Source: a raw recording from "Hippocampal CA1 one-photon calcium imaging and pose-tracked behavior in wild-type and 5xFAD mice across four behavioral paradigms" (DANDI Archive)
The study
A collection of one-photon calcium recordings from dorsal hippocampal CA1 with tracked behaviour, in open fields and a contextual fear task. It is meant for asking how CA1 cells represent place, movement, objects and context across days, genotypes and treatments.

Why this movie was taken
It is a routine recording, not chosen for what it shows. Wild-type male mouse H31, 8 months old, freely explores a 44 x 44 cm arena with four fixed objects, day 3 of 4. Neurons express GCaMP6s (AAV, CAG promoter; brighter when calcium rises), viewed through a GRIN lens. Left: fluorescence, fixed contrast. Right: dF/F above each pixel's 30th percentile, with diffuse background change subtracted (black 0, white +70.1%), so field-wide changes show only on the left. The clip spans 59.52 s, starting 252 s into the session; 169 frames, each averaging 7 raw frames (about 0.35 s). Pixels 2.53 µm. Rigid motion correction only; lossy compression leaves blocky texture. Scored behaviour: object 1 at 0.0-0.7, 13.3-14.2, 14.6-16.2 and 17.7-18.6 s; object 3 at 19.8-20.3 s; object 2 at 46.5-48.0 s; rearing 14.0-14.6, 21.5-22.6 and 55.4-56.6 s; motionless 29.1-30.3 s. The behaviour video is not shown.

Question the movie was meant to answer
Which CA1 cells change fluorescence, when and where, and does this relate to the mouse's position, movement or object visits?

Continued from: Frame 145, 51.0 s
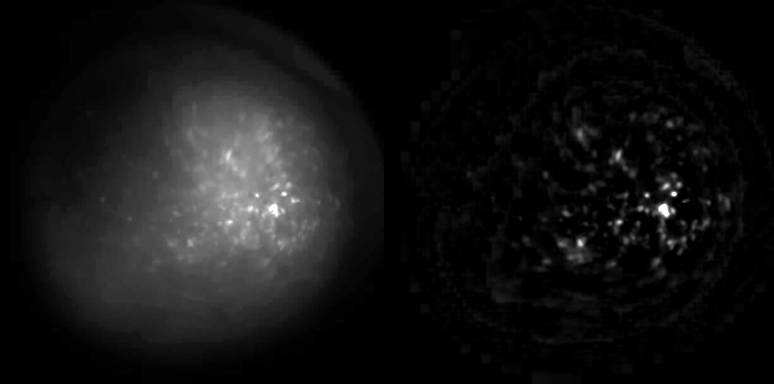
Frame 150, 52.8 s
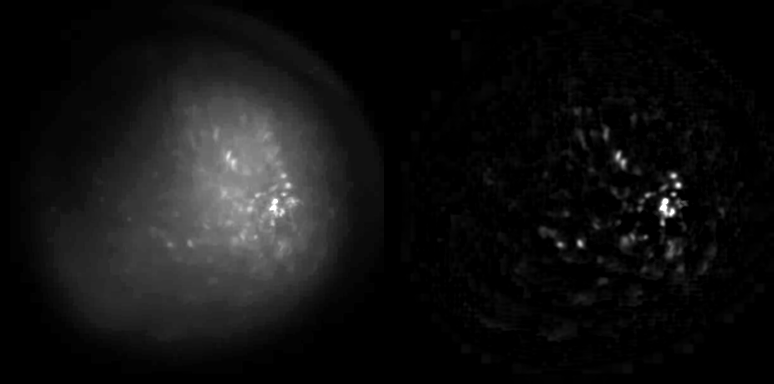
CA1 keeps its strongest activity in one small neighbourhood, but the activity now spreads across adjacent cells as weaker activity elsewhere thins out. The dominant soma stays bright while a spot just above it appears by 51.7 s and becomes very bright by 52.1 s, and another separates beside its base. This supports the earlier suspicion that its broad outline included a neighbour. The soma was probably bursting alongside these cells, though sharper focus may help separate them.

Just above, the small soma recruited at 50.3 s loses calcium after 51.4 s while two cells beyond it strengthen by 51.7–52.1 s and hold, again favouring separate drive. The elongated upper-middle cell peaks with a newly visible companion around 51.7–52.1 s, then both dim slightly; it matches the elongated cell of the post-stop burst in place and shape. The small lower soma gains a bright neighbour by 51.4 s.

Blurred patches fade by 51.7 s, so focus probably contributes to the wider thinning. The mouse is by the wall and slows from about 3 cm/s to under 0.5 cm/s from 52 s, yet the brightest cells hold, so firing tied to the place reached or to the pause fits them better than a signal of running.

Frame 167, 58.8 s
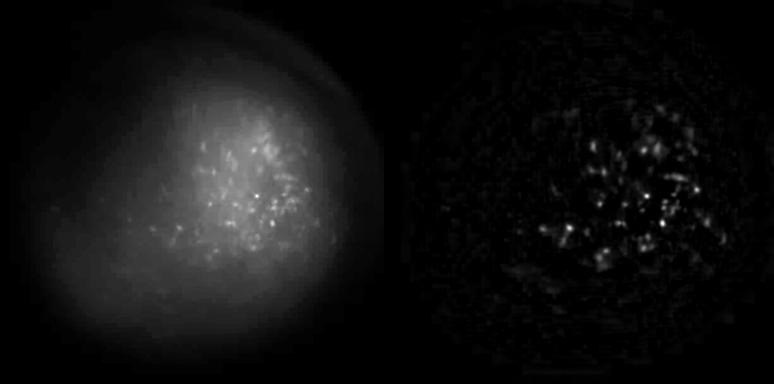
CA1 keeps its dominant neighbourhood active until the rear (55.4–56.6 s), then lets it wind down as a more distributed ensemble takes over. The two brightest somata hold nearly steady to 55.3 s; one neighbour lights up at 53.9 s as another fades, so the cluster narrows into a ring of small spots by 54.9 s without losing its main cells. Their calcium falls mainly from 56 s, during and after the rear. Prolonged bursting through 52–54 s, while the mouse is nearly still, suggests a place- or rest-related signal that ends as it moves. The upper-middle pair fades gradually.

A soma with an adjoining horizontal streak switches on at 55.3–55.6 s and an isolated soma beside the ring at 55.6–56.0 s; both then lose calcium over about two seconds, as after short bursts. Field brightening and shifting contours at the tissue edge accompany the rear, so movement may exaggerate this recruitment. By 56.7 s a cell at the base of the ring and a soma across the active region become strong. Both persist after the rear, the second dimming and then rising again by 58.8 s, when another small soma also lights up.

The old ensemble does not return once the rear ends, so brief defocusing alone is unlikely. Posture, place and movement change together here and cannot be separated.

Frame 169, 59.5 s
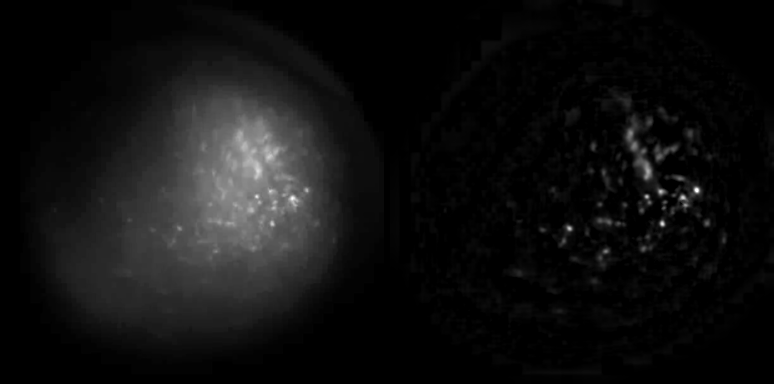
CA1 ends the clip still exchanging active cells. The small soma that lit up at 58.8 s is clearly weaker by 59.5 s, as after a brief burst, while a new soma beside it rises from 59.2 s. A cell beyond the ring becomes one of the brightest, at the place of the outer soma that dominated around 27 s, and a round soma next to it rises steeply at the place of the cell active from 15.2 s. Both are probably earlier cells firing again. The ring cells themselves keep losing calcium. The base soma and the soma across the active region dim only slightly, so both probably keep firing more than two seconds after the rear.

Above them, a diffuse oblique band strengthens over two frames as nearby compact spots fade. Its breadth suggests out-of-focus cells or processes, and focus may be shifting again, but the compact cells stay sharp, so real local firing remains possible.

No behaviour is scored here, and the mouse moves slowly by the wall. Across the minute, ensembles changed with and without object contact, so contact alone cannot explain the turnover; testing for place coding needs the mouse's full track and repeated visits.

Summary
CA1 represents experience through small, changing subsets of active neurons, shaped by excitatory input and local inhibition. Spiking lets calcium in, and GCaMP6s reports it with a decay of a second or more. Over this minute, a few strongly active cells repeatedly gave way to others, and several later fired again in new combinations. Around object 1, one soma stayed active from before contact to beyond 14.2 s, and another from 15.2 to about 22 s, through object 3 contact, before its neighbour took over by 22.3 s, during a rear. Activity thinned after the mouse halted (26–30.5 s), then a local group brightened abruptly at 31.5 s, one cell staying strong for nearly nine seconds. Wider recruitment followed at 41.1 and 45.3 s, probably exaggerated by focus. Different cells were active during object 2 contact (47.1 s) and after it (49.6–55 s), and the ensemble changed again around the last rear. Staggered rises and seconds-long signals suggest separate, often repeated bursts; onsets closer than about 0.6 s cannot be ordered reliably, because video compression refreshes at that interval.

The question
Partly answered. The movie shows which locations brightened and when. Single frames differ strongly: pattern similarity falls to about 0.35 after four seconds. Yet individual cells recur. The compact soma of the first eight seconds probably fires again at 49.6–55 s, its elongated neighbour at 40.7–47 s, and the outer soma of 26–30 s at 59.5 s, each matching in place to within a few micrometres. The two that began together returned apart. The bright spots at 17.4 s lie about 10 µm from those at 0.0 s and differ in shape, so reactivation near object 1 is not shown.

Movement matters in this clip: the pattern changed more, and activity was higher, in two-second windows when the mouse moved faster (rank correlations 0.65 and 0.58). But whole-field brightness also rose with speed (0.62), so head-motion effects may contribute. Cells were also exchanged from 26 to 46 s, when the mouse averaged 1 cm/s or less by the wall, so crossing place fields cannot explain all turnover. In another clip of this mouse, confined to a corner at about 1 cm/s, turnover continued too, with no relation to speed. Object visits were few and each engaged different cells. Only coarse zones are known, so place coding remains untested.

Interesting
First, close neighbours often followed different courses (22.3, 50.3–51.0 s). This fits two-photon work finding firing fields no more alike in nearest neighbours than in distant CA1 cells (PMC12933062). I am fairly confident of the separate courses, less of their cause. Extracting cells with overlap-aware source separation and comparing their spatial maps would test it.

Second, several neighbouring cells brightened almost together at 31.5 s, and one stayed strong for nearly nine seconds while the mouse hardly moved. A ripple-related burst could start such a group, and the prolonged cell could be one of the CA1 cells that fire at a resting place (PMC5576488), or an interneuron. Confidence is low from one event. Aligning activity to many pauses, with cell-type labelling and simultaneous field-potential recording, would help.

Third, a blurred patch resolved into spots as the lens rim brightened (41.1, 45.3 s), and the rim brightened with all three rears. Remaining sideways motion stayed near 2 µm or less, so a depth shift or an overall brightness change with head motion is more likely, and could mimic synchrony. My confidence is moderate at best, since depth was not measured; a head accelerometer and a calcium-insensitive red label would test it.

